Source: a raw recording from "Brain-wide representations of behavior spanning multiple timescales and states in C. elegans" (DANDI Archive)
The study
The authors record neurons across the head of freely crawling adult C. elegans together with locomotion and feeding, and ask how neurons represent behaviour, over which timescales, and how this depends on the animal's state.

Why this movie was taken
It is one baseline recording of a 38-worm collection, of a young adult (NeuroPAL strain SWF702) given no stimulus. Spots are neuronal nuclei, not identified here. Left: GCaMP (brighter with calcium) as recorded, turning with the head. Top right: the same, centred and rotated to hold the head roughly still. Bottom right: calcium-insensitive red nuclear markers, aligned alike; changes shared by both right panels are motion or focus. Each of the 100 frames is a maximum projection over depth of one spinning-disk volume, 0.6 s apart (0 to 59.55 s; volumes 377-476 of 1615), so depth is lost and nuclei can overlap. Displayed pixels are 0.36 µm. Contrast is fixed; bleaching is uncorrected; fast movement smears nuclei; the picture may be rotated or mirrored. The separate behaviour record gives reversals at 0.0-4.2, 15.0-21.7 and 28.3-44.5 s, and no pumping. The excerpt was not chosen for its content and may be uneventful.

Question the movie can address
Does GCaMP brightness in any nuclei change independently of the red channel, and does any change relate to the worm's movement?

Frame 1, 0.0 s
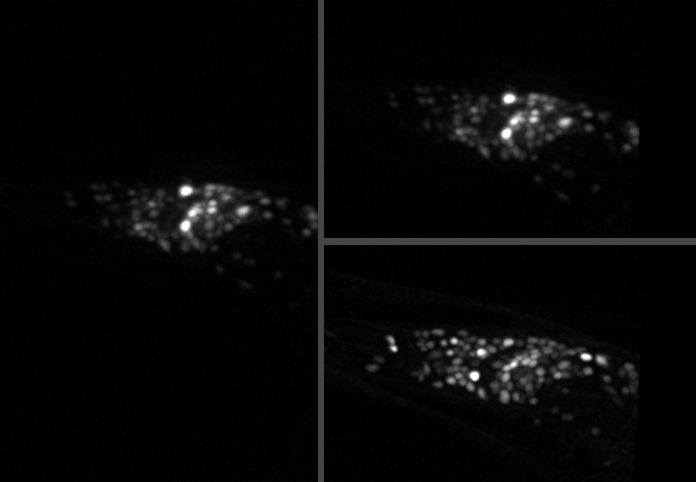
The worm's head holds most of its brain: neurons packed in ganglia around the pharynx, with processes that meet in the nerve ring. Only the nuclei are labelled here, so the ring's wiring is invisible, and the darker gap among the nuclei may be where it or the pharynx lies. When a neuron depolarises, calcium enters through voltage-gated channels and reaches the nucleus, where GCaMP brightens over roughly a second, so the signal is a slowed proxy for voltage. In other work, command interneurons such as AVA, together with AVE, RIM and AIB, are active during reversals, while AVB and RIB favour forward crawling; head motor neurons follow bending. This recording asks which nuclei follow such behaviour without any stimulus.

The worm is now reversing, according to the behaviour record, and is not pumping. A few neurons carry far more GCaMP signal than the rest: one at the edge of the dense ganglia, and another across from it with a short chain of bright neighbours. Their red signals are only moderate, while the two brightest red nuclei nearby are dim in GCaMP. The bright cells could be reversal-active neurons with high calcium, but one frame cannot exclude stronger GCaMP expression. Whether they dim after the reversal ends at 4.2 s will be the first test.

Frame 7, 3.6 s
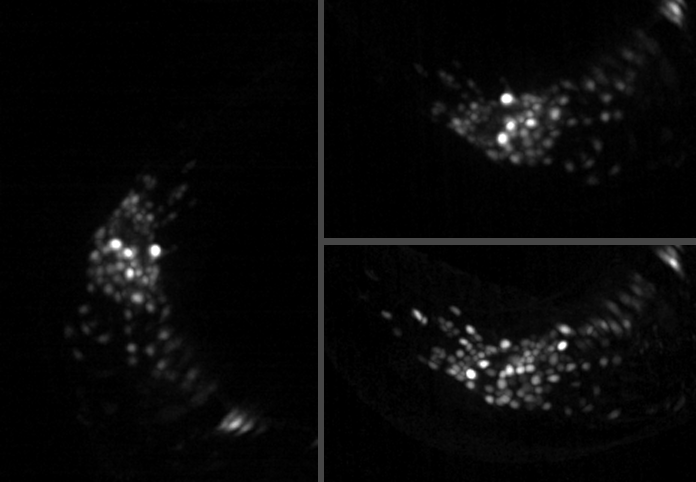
Near the end of the reversal, the worm throws its body into a new bend. The neck is first curved one way, passes through nearly straight at about 2.4 s, then curves deeply the other way by 3.6 s. The row of nuclei trailing behind the ganglia, probably ventral-cord motor neurons, moves from the outer to the inner side of the curve. If so, this is a ventral bend: muscle there shortens while the opposite side relaxes. In other work, reversals often end in a deep ventral turn, so one may be starting here.

The bright edge neuron and those across from it stay bright throughout, consistent with reversal activity but equally with strong expression. A neighbour just behind them looks brighter at 3.0 to 3.6 s; a calcium rise is possible, but sharper focus and shifting overlap could contribute. The very bright cluster farther down the body appears in both channels as it enters view, so it is not evidence of calcium activity.

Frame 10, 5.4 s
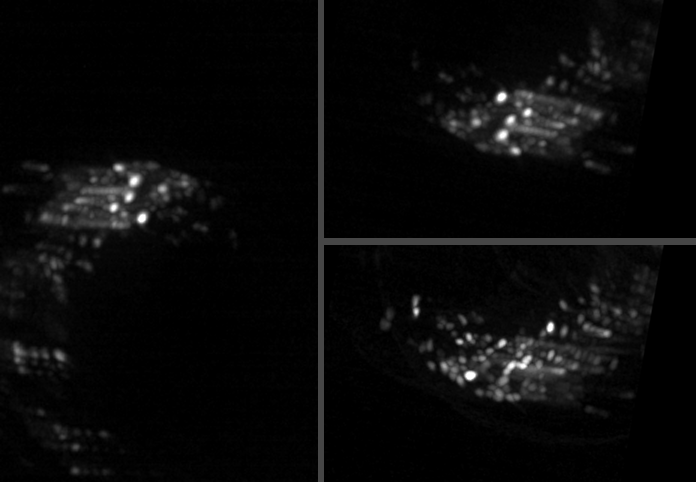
The worm deepens the bend begun earlier and sweeps its head around toward the inner side of the curve, about a quarter-turn or more by 5.4 s. The reversal ends at 4.2 s in the behaviour record, so this looks like the turn that reorients a worm before it crawls forward. The trailing nuclei stay on the inner side; if they are ventral cord, the turn is ventral. In other work, SMD and RIV neurons help drive such turns, but I cannot identify them here.

The edge neuron and the chain across from it remain conspicuous in GCaMP through 5.4 s, with no clear drop that the red channel does not also show. That argues against an immediate shut-off, but only 1.2 s have passed and nuclear calcium may clear over several seconds, so both reversal activity and strong expression remain possible. At 5.4 s nuclei are streaked and repeated in both channels by rapid movement during the volume, so their dimming cannot be read as calcium.

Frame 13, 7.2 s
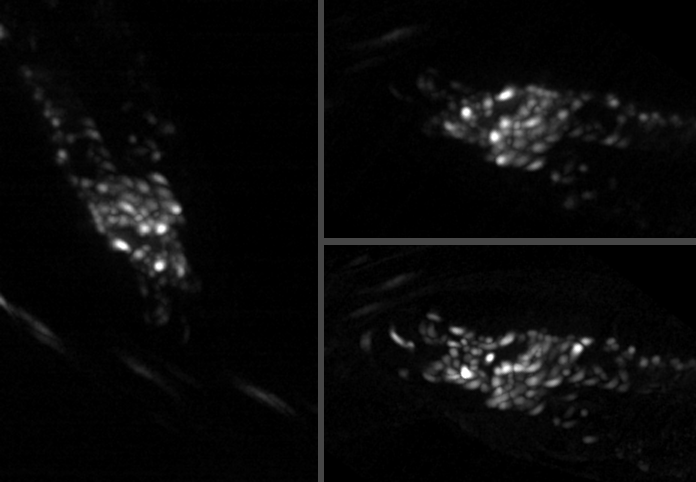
The worm completes its turn and begins to come out of it. The head keeps swinging toward the inner side of the curve, while the neck, still hooked at 6.0 s, straightens until the trailing row lines up behind the ganglia at 7.2 s. The bend has moved backward out of the neck, as expected if forward crawling is resuming. A streaked strip appearing ahead of the head in both channels is probably the worm's own body, which would suit a deep, omega-like turn.

One neuron in the nose-side group, just across the dark gap, brightens in GCaMP from 5.4 s to 7.2 s without an obvious matching rise in red. This is the best candidate so far for calcium entry around the turn, though crowded neighbours and shifting overlap weaken it.

The edge neuron and much of the chain remain bright 3 s after the reversal. That weakens a purely reversal-locked explanation, but slow decay remains possible, and blur at 7.2 s hides modest dimming.

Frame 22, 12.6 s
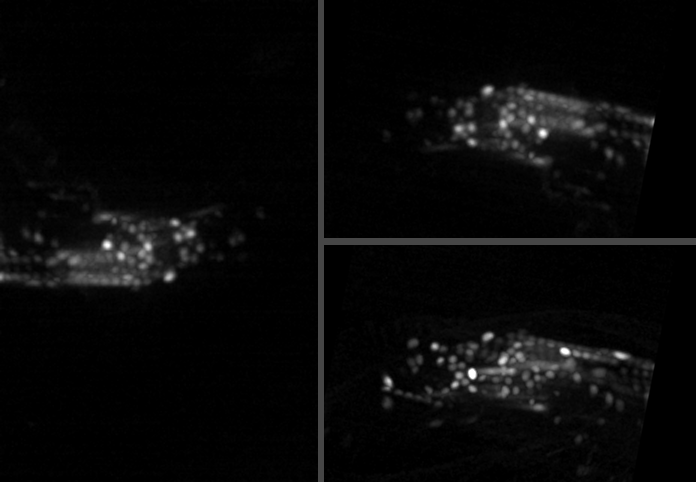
The worm leaves the turn and crawls forward, probably passing alternating bends along its body: the neck is nearly straight at 9.6 s, curves toward the trailing row at 10.8 s and away from it at 12.0 s. If that row is ventral cord, this is a ventral-to-dorsal switch. The streaked strips, probably its own body, disappear by 10.8 s as the head moves clear.

The nose-side neuron that brightened around the turn fades to about its neighbours' level by 9.6 to 10.8 s without a clear matching fall in red. That strengthens the case for a calcium transient tied to the turn, though one event cannot establish this.

The edge neuron dims steadily while the worm crawls forward: its GCaMP falls by about a quarter from 7.2 to 10.8 s with red unchanged, and by about 40% by 12.0 s while red falls by only a fifth. The bright neuron on the gap's rear border fades over the same seconds. Slow clearance of calcium gathered during the reversal now explains both cells better than constant strong expression does. A neuron at the rear of the dense group becomes conspicuous in GCaMP by 12.0 to 12.6 s, but its weak red signal rises as well, so that change is tentative, and rapid movement at 12.6 s streaks many nuclei in both channels.

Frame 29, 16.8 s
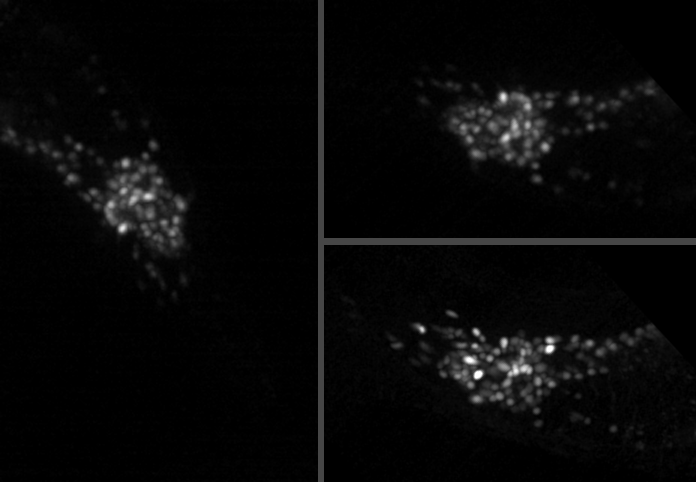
The worm bends the other way and then switches from forward crawling to reversal. From 13.2 to 14.4 s the neck curves with the trailing row on its outer side, a dorsal bend if that row is ventral cord. The reversal starts at 15.0 s in the behaviour record, with rapid movement streaking both channels at 15.6 s. By 16.8 s the neck has flipped so that the row lies inside the curve.

The edge neuron is at its weakest at 14.4 to 15.6 s, when its GCaMP is about half its level just after the first reversal. It then gains nearly half again by 16.8 s, faster than its red signal, so calcium probably enters within a second or two of the switch to backing. The neuron on the gap's rear border also gains GCaMP relative to red by 16.2 s. Both reopen the reversal-active reading, although changed overlap as the head bends and the dark gap closes up could contribute.

The rear neuron stays bright in GCaMP through 14.4 s and is still clear at 16.2 s, about a second into the reversal, before looking weaker at 16.8 s together with its red. It therefore does not switch off at the transition. It could still favour forward crawling, as AVB and RIB do in other work, but I cannot identify it.

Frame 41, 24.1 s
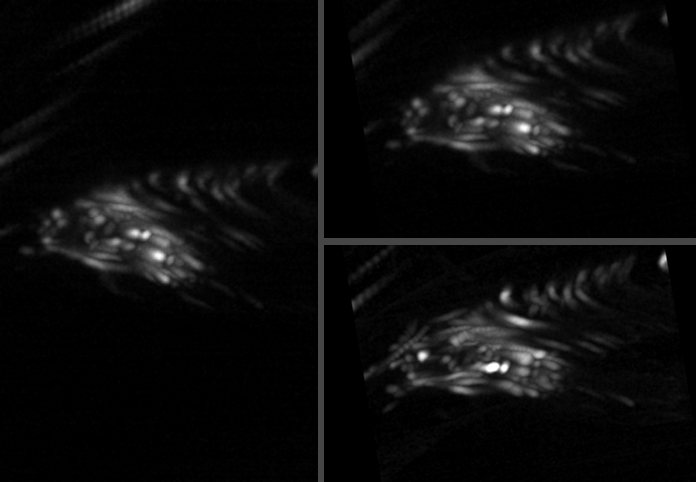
The worm carries its second reversal through to another deep bend and reorients. Its neck straightens by 19.2 s and bends briefly away from the trailing row by 20.5 s. By 21.7 s, as the reversal ends, the neck curves with the row inside, and the curve is still deep at 22.9 s. Both reversals have now ended with the bend toward the same side, ventral if the row is ventral cord, consistent with a repeated reversal-to-turn programme.

The edge neuron climbs in GCaMP through the reversal, by about a third from 16.8 to 21.7 s, as does a neuron across the ganglia on the gap's rear border. Neither shows a matching lasting rise in red. The edge neuron keeps climbing whether the neck is straight or bent either way, so posture alone explains it poorly, and reversal-related calcium is now more likely than constant strong expression. It is only slightly lower at 22.9 s, again suggesting slow clearance or activity continuing into the turn.

Across the gap, a nose-side neuron that was inconspicuous through the reversal brightens at 22.9 s and strongly by 23.5 s, while its red stays low. It starts little more than a second after backing ends, as did the transient around the first turn, so this may be the same turn-related cell. Rapid movement at 24.1 s streaks both channels and hides what follows.

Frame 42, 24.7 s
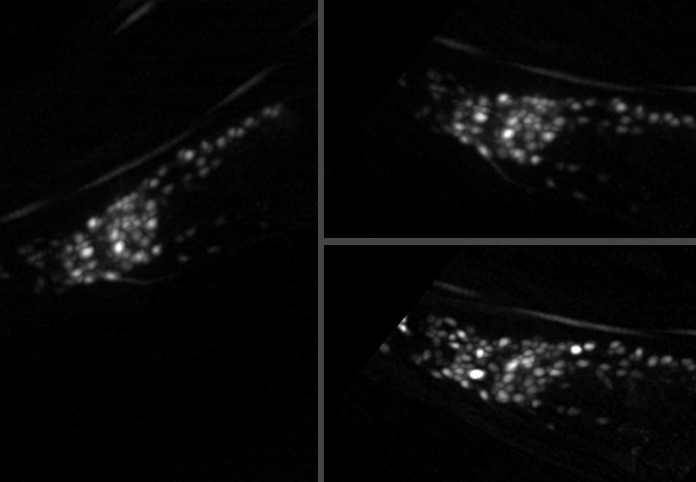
The worm is coming out of its second turn. Its neck, deeply curved at 22.9 s, is now nearly straight, with the trailing row lined up behind the ganglia, so the bend has probably passed farther back along the body. The streaked strip beside it, present in both channels, is probably its own body sliding past the tracked head. It lies on the same side as the trailing row, which suits an omega-like turn toward that side.

A nose-side neuron just across the dark gap is prominent in GCaMP, about 3 s after the reversal ended. It was already bright at 23.5 s, so the rise began before the rapid movement at 24.1 s, and its own red signal is weak; the brighter red nucleus lies beside it. This repeats the transient at 7.2 s at much the same delay, which strengthens a link with turning if it is the same cell. In other work, RIV, SMB and SAAD gain calcium during turns (PMC10617738), but I cannot identify this one.

The edge neuron is weaker than at the end of the reversal and no longer rivals the neuron on the gap's rear border. That fits slow clearance after reversal, though its red is lower too in this posture.

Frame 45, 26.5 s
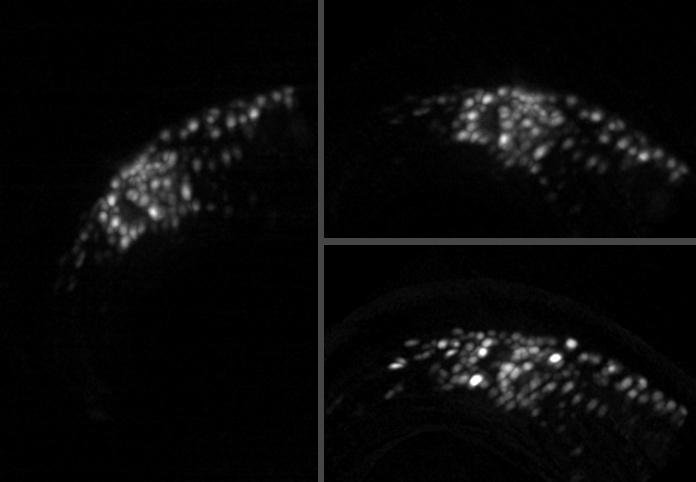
The worm leaves its turn and throws its neck into the opposite bend. Rapid movement at 25.3 s smears both channels, its own body is clear of the head by 25.9 s, and by 26.5 s the trailing row lies along the outside of a deep curve. If that row is ventral cord, dorsal muscle is now contracting, the same ventral-to-dorsal switch that followed the first turn.

The nose-side turn neuron is only moderately bright at 25.9 s and less distinct by 26.5 s, so its rise has again lasted only a few seconds. Other nose-side neurons are brighter than during the reversal, and the GCaMP signal of that whole group has risen by more than half relative to red since 21.7 s. Activity on this side of the gap may therefore go with leaving reversal, while the single neuron marks the turn itself.

The edge neuron keeps clearing: at 25.9 to 26.5 s its GCaMP is about a quarter lower relative to red than at 22.9 s. The neuron on the gap's rear border also declines, more slowly. A neuron at the rear of the dense group stands out in GCaMP while its red is weak. If it is the cell seen at 12.6 to 14.4 s, it could follow forward crawling or dorsal bending; both coincide here.

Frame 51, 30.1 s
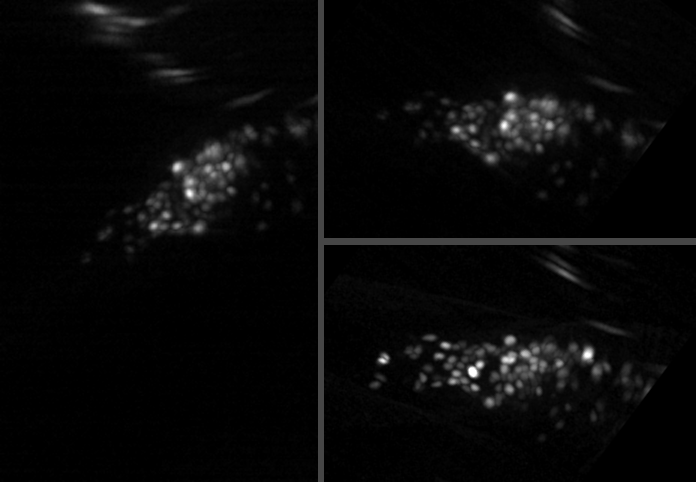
The worm deepens its bend until about 27.7 s and then backs out of it, starting a third reversal at 28.3 s in the behaviour record. The trailing row lies outside the curve, which would make this a dorsal bend if the row is ventral cord. The neck unbends gradually through 29.5 s and is nearly straight by 30.1 s.

The edge neuron reaches a low point at 27.7 to 28.3 s, then gains GCaMP from 28.9 s and is about half again brighter by 30.1 s, while its red does not rise overall. This repeats the previous reversal, and a rise beginning within a second of backing suits calcium entry, so it strengthens the reversal link. The neuron on the gap's rear border joins it, gaining GCaMP relative to red from 28.3 to 30.1 s, which makes it a second reversal candidate.

The nose-side group does the opposite. Its GCaMP is highest relative to red at about 27.1 s, just before the switch, and falls by almost a third by 30.1 s, so forward and backward states appear to recruit different cells. The rear neuron is less prominent after 28.3 s but does not clearly switch off, leaving its forward link tentative.

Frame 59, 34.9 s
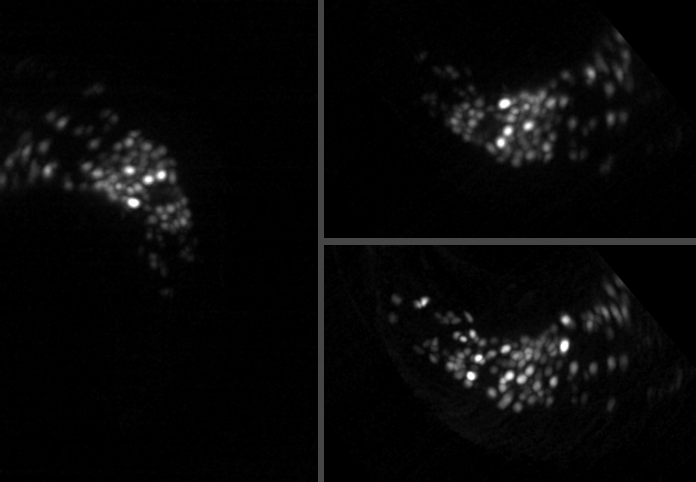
The worm keeps reversing, and by 32.5 s its neck curves with the trailing row inside, a ventral bend if that row is ventral cord. The curve lasts through 34.9 s while the whole head rotates by more than a quarter-turn toward the outer side. That direction suits a worm backing along its own curved path rather than sweeping its head inward as in the turns that ended the earlier reversals.

The edge neuron is the brightest GCaMP nucleus from 32.5 to 34.9 s, having gained about a third more since 30.1 s, while its red signal stays moderate. This strengthens the link between its calcium and reversal. The gap-border pair is bright with it. A neuron just behind the pair also brightens from 32.5 to 34.9 s, but its red rises at least as much, so better focus or overlap explains it without any new recruitment.

The nose-side turn candidate is not prominent despite the deep bend, so this posture alone probably does not drive it. The nose-side group as a whole keeps dimming in GCaMP as the reversal continues.

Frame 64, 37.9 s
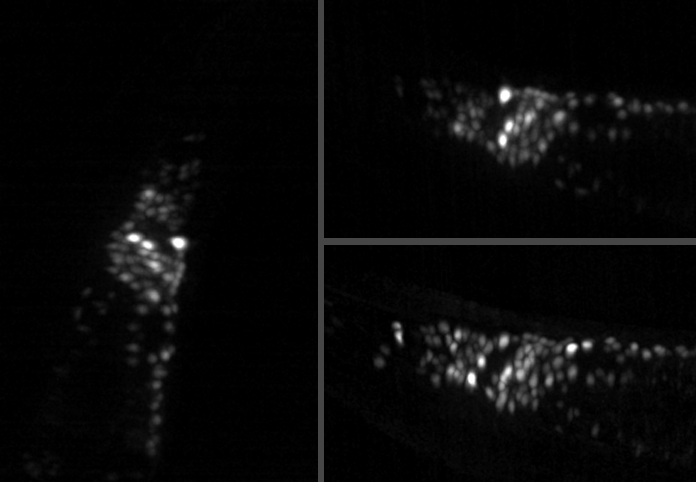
The worm keeps backing up and lets the ventral-looking bend pass out of its neck. The neck unbends from 36.1 s and is nearly straight by 37.9 s, while the head rotates by well over a quarter-turn toward the outer side of the earlier curve. This suits the worm retracing a curved path, with the bend probably travelling forward into the head, as waves do in reversal. The trailing nuclei now extend well down the body in a slender row along one edge, strengthening the view that they are ventral-cord motor neurons and that the edge neuron lies ventrally.

The edge neuron remains very bright in GCaMP as the posture changes, while its red signal stays moderate. That fits calcium sustained through reversal better than bend-locked activity. The gap-border pair stays bright too.

The neuron behind the gap-border pair fades from 34.9 to 37.3 s, but its red fades by as much, so the worm's changing posture and not its calcium probably accounts for this. The nose-side group continues to dim, and its GCaMP relative to red is now close to the level seen at the start of the excerpt, also during backing.

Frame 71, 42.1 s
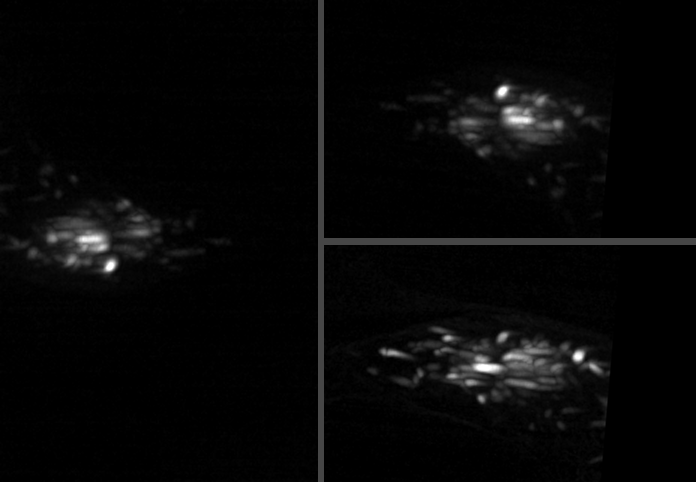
The worm keeps reversing, and a dorsal-looking bend travels up its body toward the head, as expected when posterior motor neurons lead. The trailing row curves first far behind the head at 38.5 to 39.1 s, then nearer the ganglia by 40.9 to 41.5 s, with the row outside the curve. The head rotates by roughly a quarter-turn toward that outer side. At 42.1 s nuclei in both channels smear along the head's long axis, which suits rapid backing.

The edge neuron stays very bright in GCaMP through 41.5 s, with only moderate red. In this one reversal it has now stayed bright through a ventral-looking bend, a straight neck and a dorsal-looking bend, so its calcium probably tracks the reversal state rather than bending.

The rear neuron does not stand out during this bend. That favours forward crawling over dorsal bending as its correlate, though its identity across postures is uncertain. The gap-border pair stays prominent through 41.5 s, its outer member more so.

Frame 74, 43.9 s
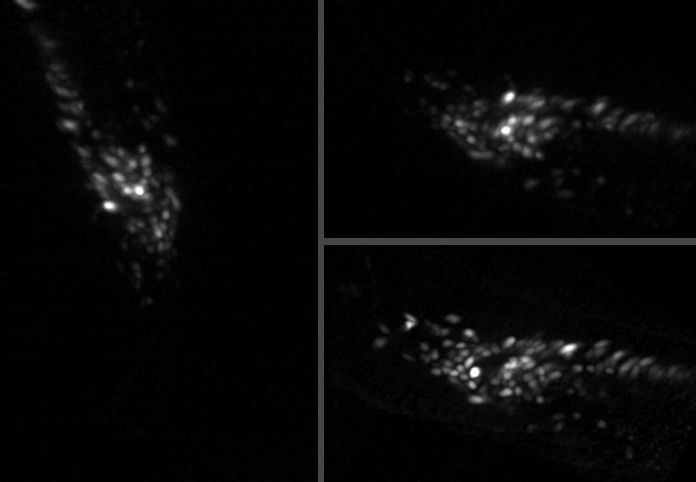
The worm unbends its neck near the end of its third reversal and begins tipping its nose toward the ventral-looking side. At 42.7 to 43.3 s the trailing row still lies outside a dorsal-looking curve, but by 43.9 s the neck is almost straight and the nose-side nuclei lean toward the edge neuron's side. The whole head has rotated that way by about 60 to 70 degrees. Backing along a curved path could supply much of this rotation, but the nose's new tilt suggests ventral head muscle is starting to contract. Both earlier reversals ended in the same direction, so a third turn is probably being prepared.

The edge neuron remains very bright in GCaMP with moderate red through 43.9 s, so its calcium has not clearly fallen before the recorded reversal end at 44.5 s. The gap-border pair also stays bright. The nose-side turn candidate is not prominent; if turning recruits it, it should brighten in the next few seconds.

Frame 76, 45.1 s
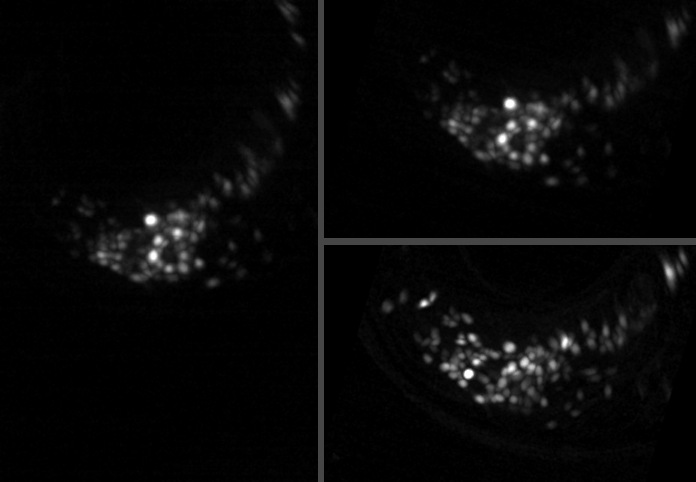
The worm ends its third reversal by turning toward the same side as after the first two. The bend begins at the nose, which hooks sharply toward the edge neuron's side at 44.5 s while the trailing row is still almost straight. By 45.1 s the curve has spread into the neck, with the row inside it, and the head has swung through well over a quarter-turn. Ventral head muscle probably contracts first, followed by ventral neck muscle, so the bend now runs from head to tail, opposite to the wave seen during backing. This bears out the turn suspected at 43.9 s.

The edge neuron stays very bright in GCaMP 0.6 s past the recorded reversal end, too soon to judge its decay. The neuron behind the gap-border pair stands out again, as in the ventral-looking bend at 32.5 to 34.9 s, but its red brightens alongside it both times. The bend probably brings that nucleus into a clearer position, so it gives no evidence of bend-locked calcium. The nose-side turn candidate is not yet prominent, but after the earlier reversals it rose about a second after backing ended, so it would not be expected yet.

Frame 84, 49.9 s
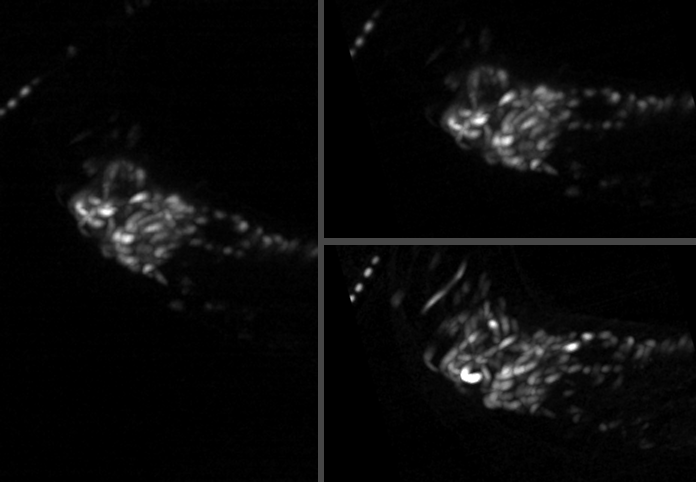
The worm completes its third turn and straightens: the deep ventral-looking bend leaves the neck between 45.7 and 46.9 s. By 47.5 s the trailing row lies along the outside of a shallow opposite curve. A beaded row beside the head, probably its own ventral cord, suits a body still folded toward that side. At 49.9 s smearing in both channels and a nose tilted toward the edge neuron's side suggest another rapid head swing.

The nose-side turn neuron probably begins to brighten at 45.7 s, about 1.2 s after backing ended, and grows through 46.9 to 49.3 s. It has now risen at a similar delay after all three reversals, although this time it is still climbing 5 s later instead of peaking at 2 to 3 s. Its neighbours on that side of the gap brighten too, and the group's GCaMP rises by about three-quarters relative to red between 44.5 and 49.3 s. Crowding still makes exact identities uncertain.

The edge neuron loses GCaMP relative to red, from at least 1.3 times its red level at 43.9 s to about equal by 47.5 to 49.3 s, and it no longer dominates. This slow, partial fall supports reversal-linked calcium that outlasts the backing. The neuron behind the gap-border pair remains conspicuous, but in both channels.

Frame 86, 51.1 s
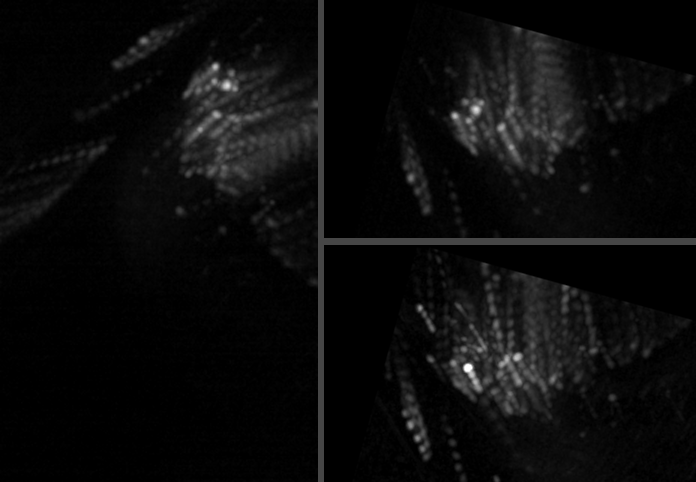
The worm swings its head back toward the ventral-looking side, following the shallow opposite curve it held after the turn. By 50.5 s the head has rotated by roughly 45 degrees or more, and the trailing row now lies inside the curve. Ventral head and neck muscle is probably contracting again, either as the next half-cycle of forward crawling or as a renewed turn. No reversal is recorded here. At 51.1 s rapid displacement repeats nuclei, including those of the worm's own nearby body, in both channels.

At 50.5 s the nose-side turn neuron is the brightest GCaMP nucleus, while its own red is weak and the stronger red nucleus lies beside it; that group still stands out at 51.1 s. It has been climbing since soon after the reversal ended, so this is a longer rise than after the first two turns. The renewed ventral-looking swing may be prolonging it, or the whole nose-side group may simply be more active away from reversal.

The edge neuron remains visible at 50.5 s without dominating, at about the same GCaMP-to-red level as at 49.3 s, consistent with incomplete clearance after reversal; smearing prevents judging it at 51.1 s.

